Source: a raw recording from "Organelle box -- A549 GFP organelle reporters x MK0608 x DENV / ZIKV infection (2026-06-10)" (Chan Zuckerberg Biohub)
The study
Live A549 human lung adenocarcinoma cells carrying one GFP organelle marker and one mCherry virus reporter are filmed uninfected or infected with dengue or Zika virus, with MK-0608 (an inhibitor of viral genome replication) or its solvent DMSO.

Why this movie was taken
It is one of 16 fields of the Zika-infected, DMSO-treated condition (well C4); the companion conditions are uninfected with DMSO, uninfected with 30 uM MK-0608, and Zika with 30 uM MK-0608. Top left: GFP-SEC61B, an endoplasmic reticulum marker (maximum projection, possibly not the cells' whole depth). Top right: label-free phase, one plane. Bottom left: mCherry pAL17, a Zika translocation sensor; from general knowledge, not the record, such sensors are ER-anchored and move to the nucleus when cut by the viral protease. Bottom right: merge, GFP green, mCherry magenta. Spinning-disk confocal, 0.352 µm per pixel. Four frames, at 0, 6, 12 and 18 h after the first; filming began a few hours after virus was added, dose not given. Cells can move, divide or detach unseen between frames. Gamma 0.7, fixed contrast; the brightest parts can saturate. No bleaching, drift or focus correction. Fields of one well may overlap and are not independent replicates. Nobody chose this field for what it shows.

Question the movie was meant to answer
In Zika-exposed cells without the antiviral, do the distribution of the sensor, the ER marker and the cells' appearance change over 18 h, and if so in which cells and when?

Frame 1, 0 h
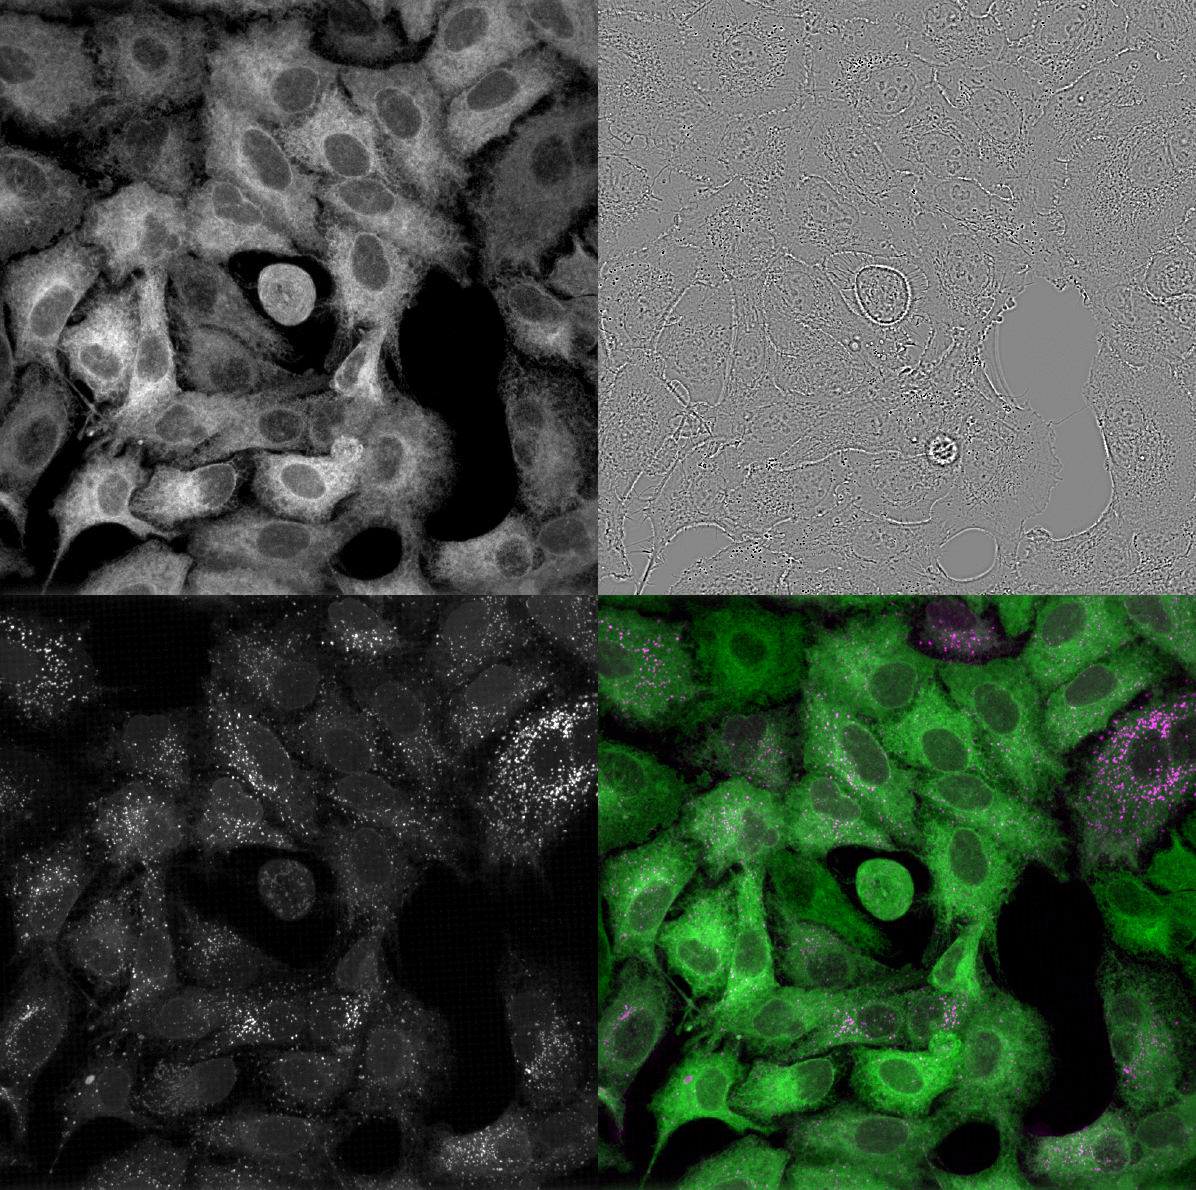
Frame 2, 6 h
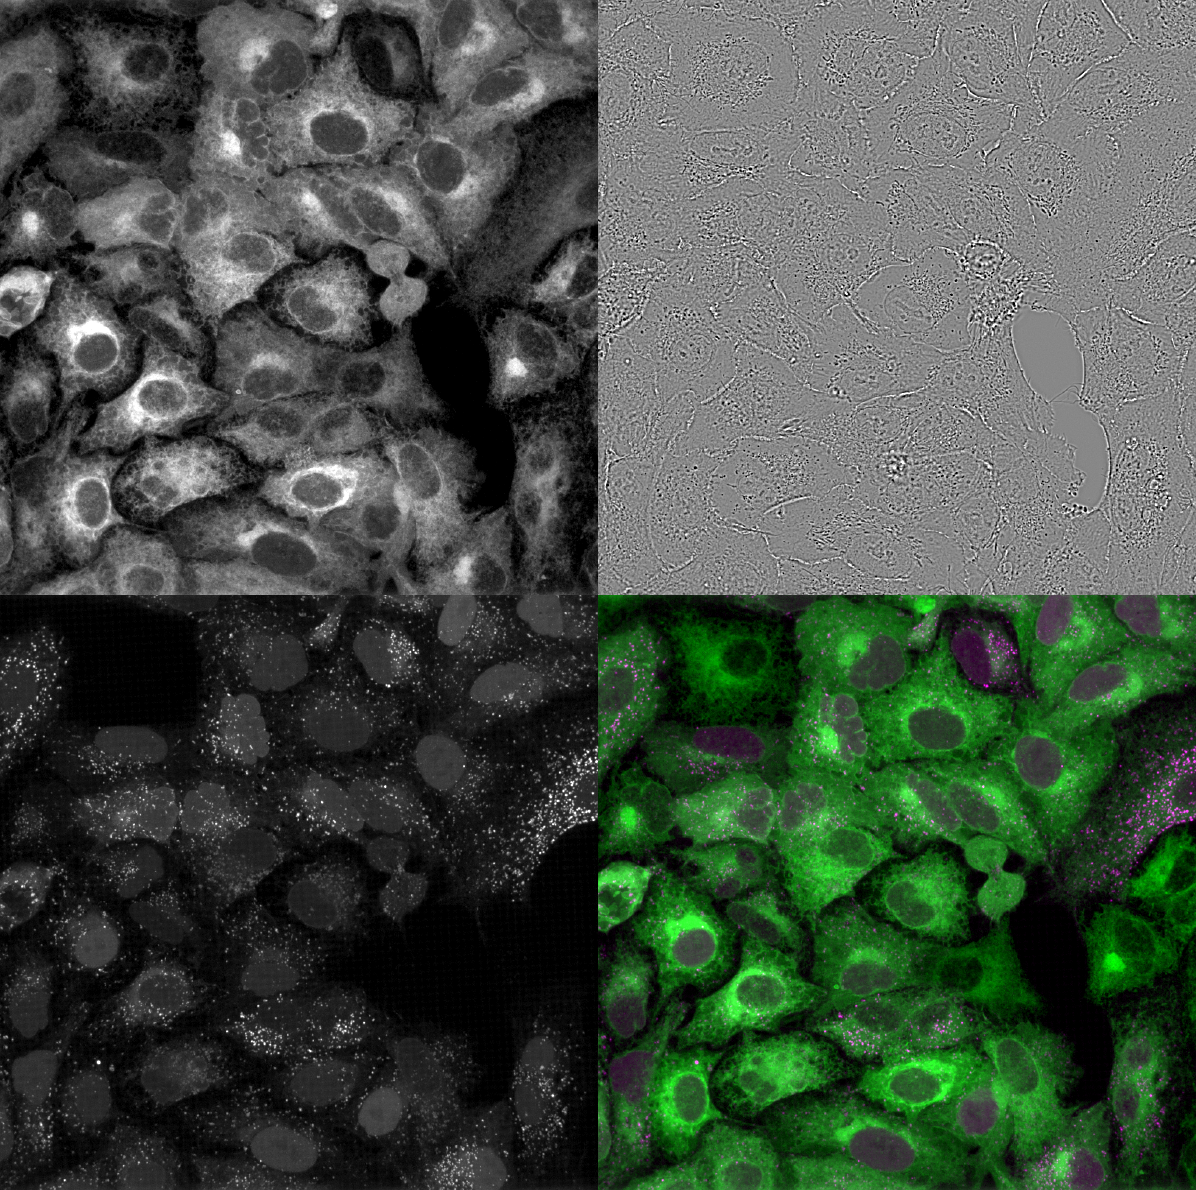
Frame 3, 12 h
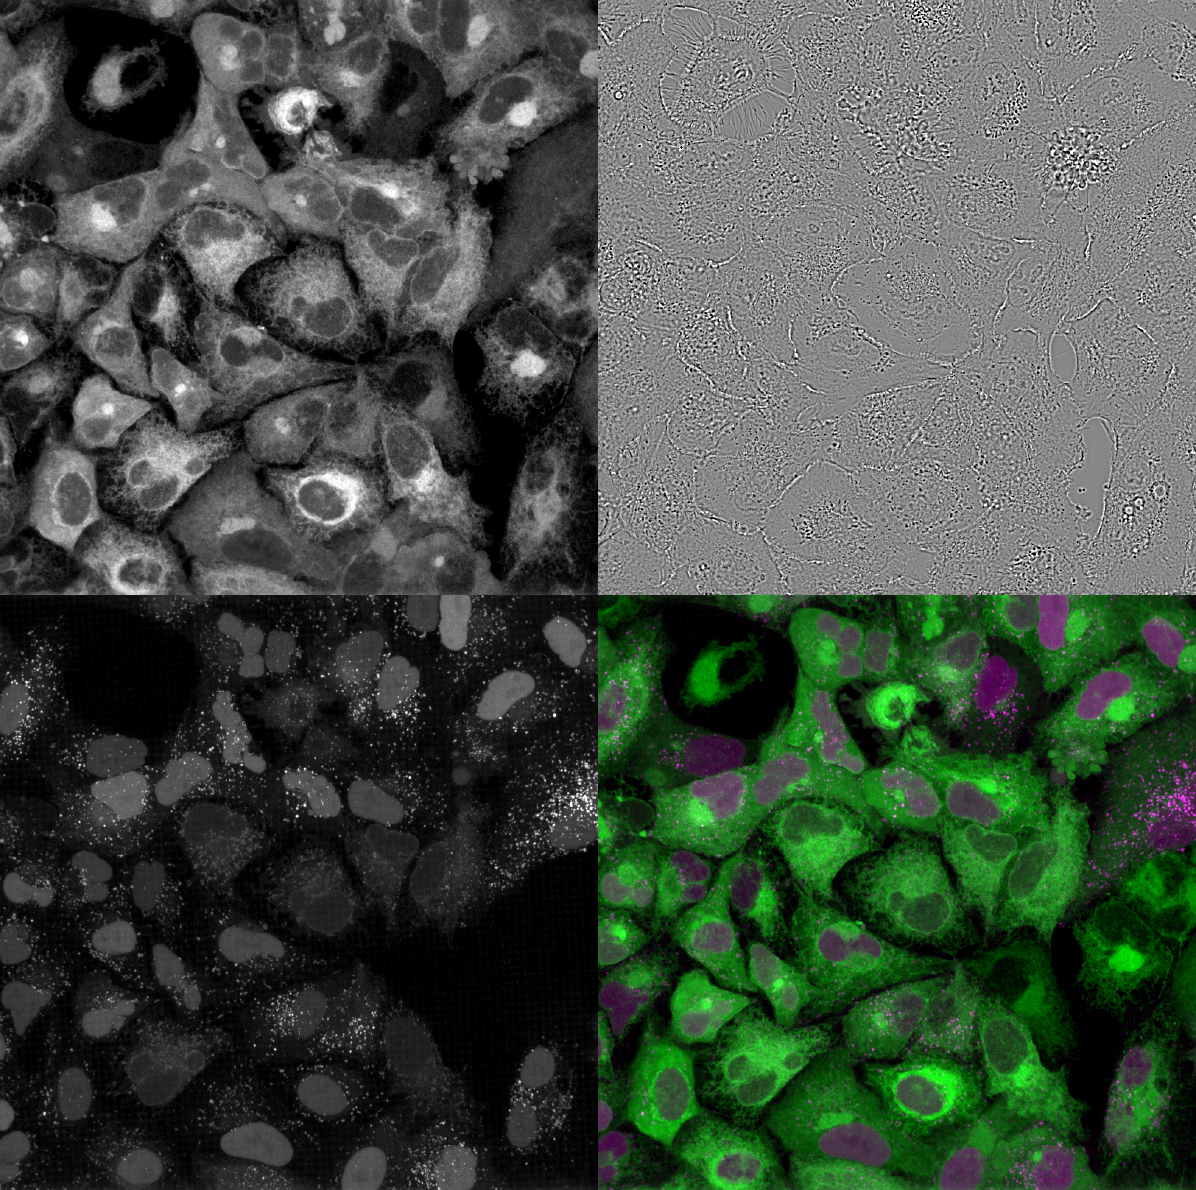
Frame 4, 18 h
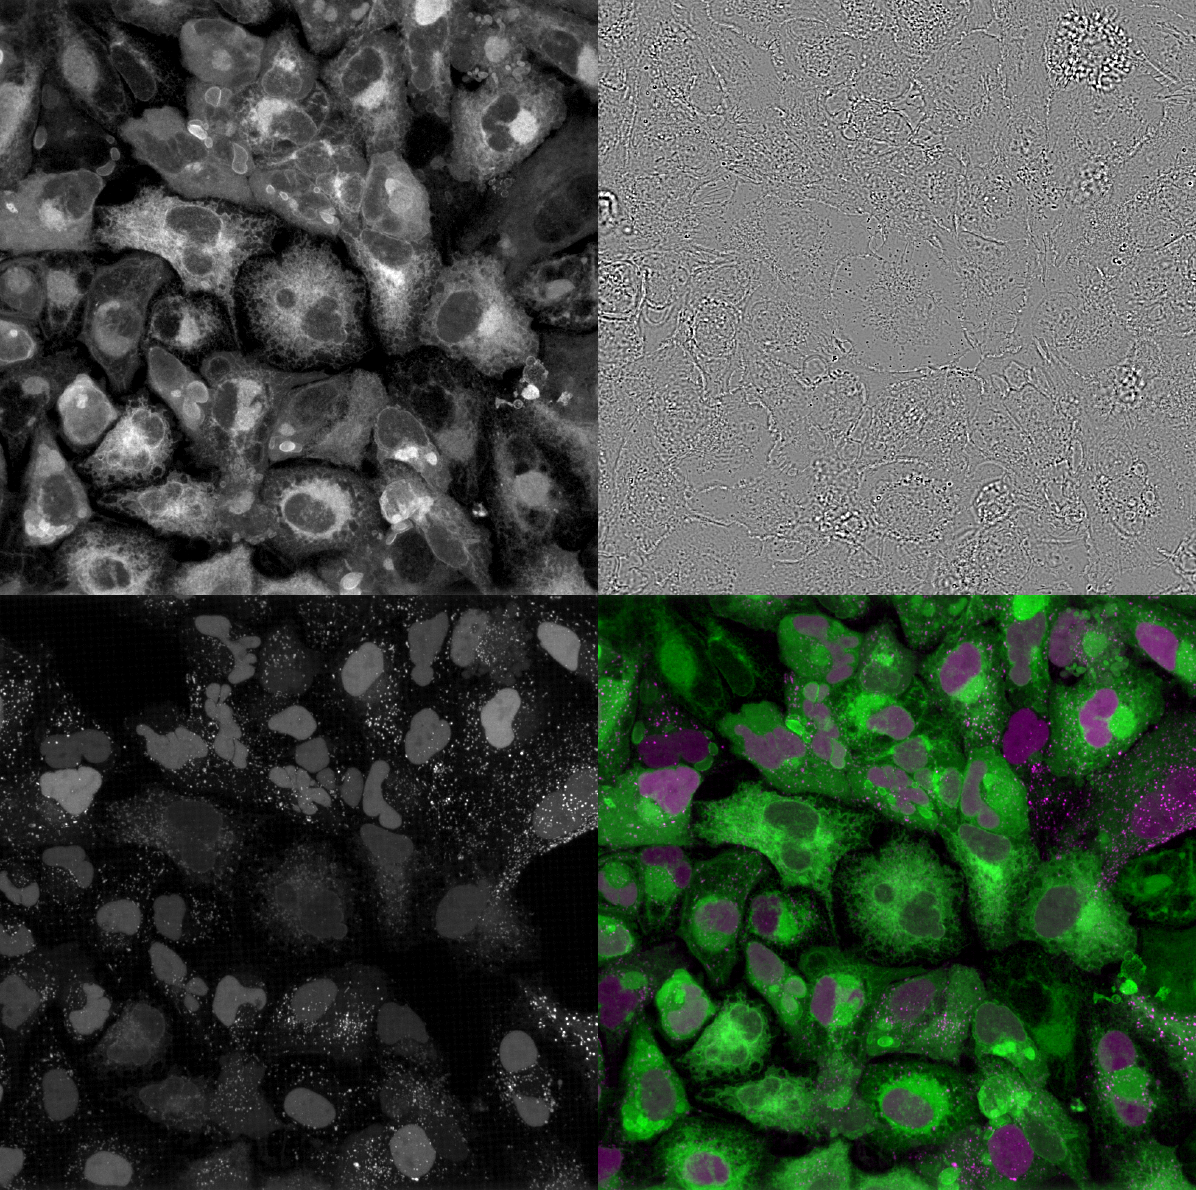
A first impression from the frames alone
Nuclei fold around a single compact SEC61B mass. Seen: compact juxtanuclear ER masses sit in the hollow of kidney-shaped, lobed or notched nuclei from 6 h, and the notch is deepest at 18 h. Known: flaviviruses remodel ER near the nucleus, and Zika rearranges microtubules there. Inference: the mass pushes on the nucleus, or cytoskeletal pulling at the centrosome shapes both. The direction of cause is open, because some nuclei were lobed at 0 h and SEC61B does not resolve replication compartments.

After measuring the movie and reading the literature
Zika-remodelled ER sits in bean-shaped nuclei
In three filmed fields of one Zika-infected well of lung cells, bright lumps of endoplasmic reticulum form beside the nucleus and, where the nucleus is notched, the brightest such material lies in the notch in 23 of 42 cases, which resembles a published Zika effect in another cell type.

The test this finding most needs could not be made. Uninfected nuclei could not be segmented reliably, and by eye many uninfected A549 nuclei are lobed and face bright ER. That Zika increases notching here is therefore not shown.

What is seen: compact SEC61B masses form beside nuclei from 6 h. A crude count of GFP peaks rises from 20-23 to 68-75 per field over 18 h in 3 of 3 infected fields of one well, stays at or below 18 in 2 of 2 uninfected fields, and in 2 of 2 Zika plus MK-0608 fields rises only at 18 h, to 47-48. Many cells with masses have nuclear sensor, but some do not; this was not counted.

Masses and hollows are paired. Around 87 sensor-positive nuclei at 18 h, bright ER lies preferentially against concave outline (mean rho 0.30; largest of 300 shuffled values 0.09). In 23 of 42 notched nuclei the brightest adjoining ER is in the hollow, against 21% by chance. In 19 it is not; 53 of 87 nuclei are not strongly lobed (solidity at least 0.90); and solidity is unrelated to mass brightness (rho -0.04). Because normal ER also sits in nuclear hollows, the pairing may predate infection.

Order is mixed. Of five cells with usable outlines, two show a mass before a deeper notch: F (3.6, 3.6, 7.0 px, with a compact mass by 12 h) and H (solidity 0.95 at 6 h, 0.68 at 18 h, the mass by then diffuse). Three do not: A's notch became shallower as its mass sharpened (10.0, 5.8, 6.3 px), C was already concave at 6 h, and E stayed smooth beside a mass at 6 and 12 h. The cells were picked by eye and identity is inferred. Pushing by the mass, centrosomal pulling and pre-existing lobes are all untested as causes.

GFP is a maximum projection, so depth is lost and thick regions look brighter. The outlines used for pairing come from mCherry, where notches are missing nuclear signal, so overlap alone is an unlikely explanation.

The closest result is PMC8699624: in SNB19 cells Zika condenses the ER into one juxtanuclear viroplasm, and 'the nucleus is typically distorted into a concave bean-like shape adjacent to the viroplasm'. PMC10754076 shows live perinuclear ER concentration whose movement does not need microtubules or actin. The archive record reports nothing on this and has no paper.

Verdict: probably a live A549 example of a published phenotype. Little is left as new: an order seen in 2 of 5 cells at 6 h spacing. Filming every 10-15 minutes with a nuclear label, infected beside uninfected, would settle it.

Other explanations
(a) Pre-existing lobes: A549 nuclei are often kidney-shaped, ER normally lies in the hollow, and the mass merely brightens what was there. For: uninfected nuclei, cells A and C concave at 6 h. Against: F and H deepened after a mass was present. About 40%; not excluded, because the pairing test has no uninfected counterpart. (b) Centrosome or microtubule pulling shapes both. For: published centrosome in the viroplasm core. Against: compartments still form without microtubules. Untested; about 20%, overlapping. (c) Rounding, crowding or dying lobes the nucleus independently of the mass. For: the multi-lobed upper group with vesicles, H lobed after its mass disperses, cell I in the main field lobed with no compact mass. About 25% for the multi-lobed subset. (d) Projection overlap, below 10%: the GFP is a maximum projection, so a mass lying over or under the nucleus can look beside it and thickness adds apparent brightness; but outlines in a check were drawn from mCherry, where the notches appear as missing nuclear signal. Depth is not resolved.

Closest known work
Nearest, PMC8699624 (opened): Zika in SNB19 cells; ER condenses into one juxtanuclear viroplasm (23% of infected cells at 12 h, 79% at 24 h) and 'the nucleus is typically distorted into a concave bean-like shape adjacent to the viroplasm', citing Fig. 1a-e,h and Movie S1 (text read, figure not seen). Same: compact ER mass, concave nucleus, similar time scale. Differs: astrocytoma line; nuclear shape described, not measured, in the passages read. What is left as new: only the A549 live example and an order seen in 2 of 5 cells. PMC10754076 (opened): live imaging of perinuclear ER replication compartments with dsRNA, movement independent of microtubules and actin; no indentation in the passages read. PMC13517270 (opened): NS3 alone builds a similar compartment; toroid with centrosome in its core; no nuclear-shape terms found. PMC8435300 (opened): ultrastructure of Zika factories; no indentation passage found. PMC3447744 (abstract only): cytomegalovirus kidney-shaped nucleus around its assembly compartment. PMC9640912 (abstract only): live ER reporter in dengue.

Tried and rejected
Automatic segmentation of uninfected nuclei by mCherry/GFP ratio, extremal-region search and seeded thresholds: outlines followed intercellular gaps or cut nuclei, so no uninfected solidity is reported. Solidity against mass brightness: no relation. Outlines for B at 6 and 18 h, E at 18 h, H at 12 h and K merged with neighbours or background and are not used; D, G, I, J and L were viewed but not measured, and G and J could not be followed with confidence. The sensor-to-mass association was judged by eye and not counted. Refuters: notches in uninfected cells exist but rates could not be compared; notch before or without a mass-linked deepening is seen in A and C; persistence after dispersal in H. Not possible here: finer time steps, lamin, centrosome or dsRNA labels, microtubule disruption.

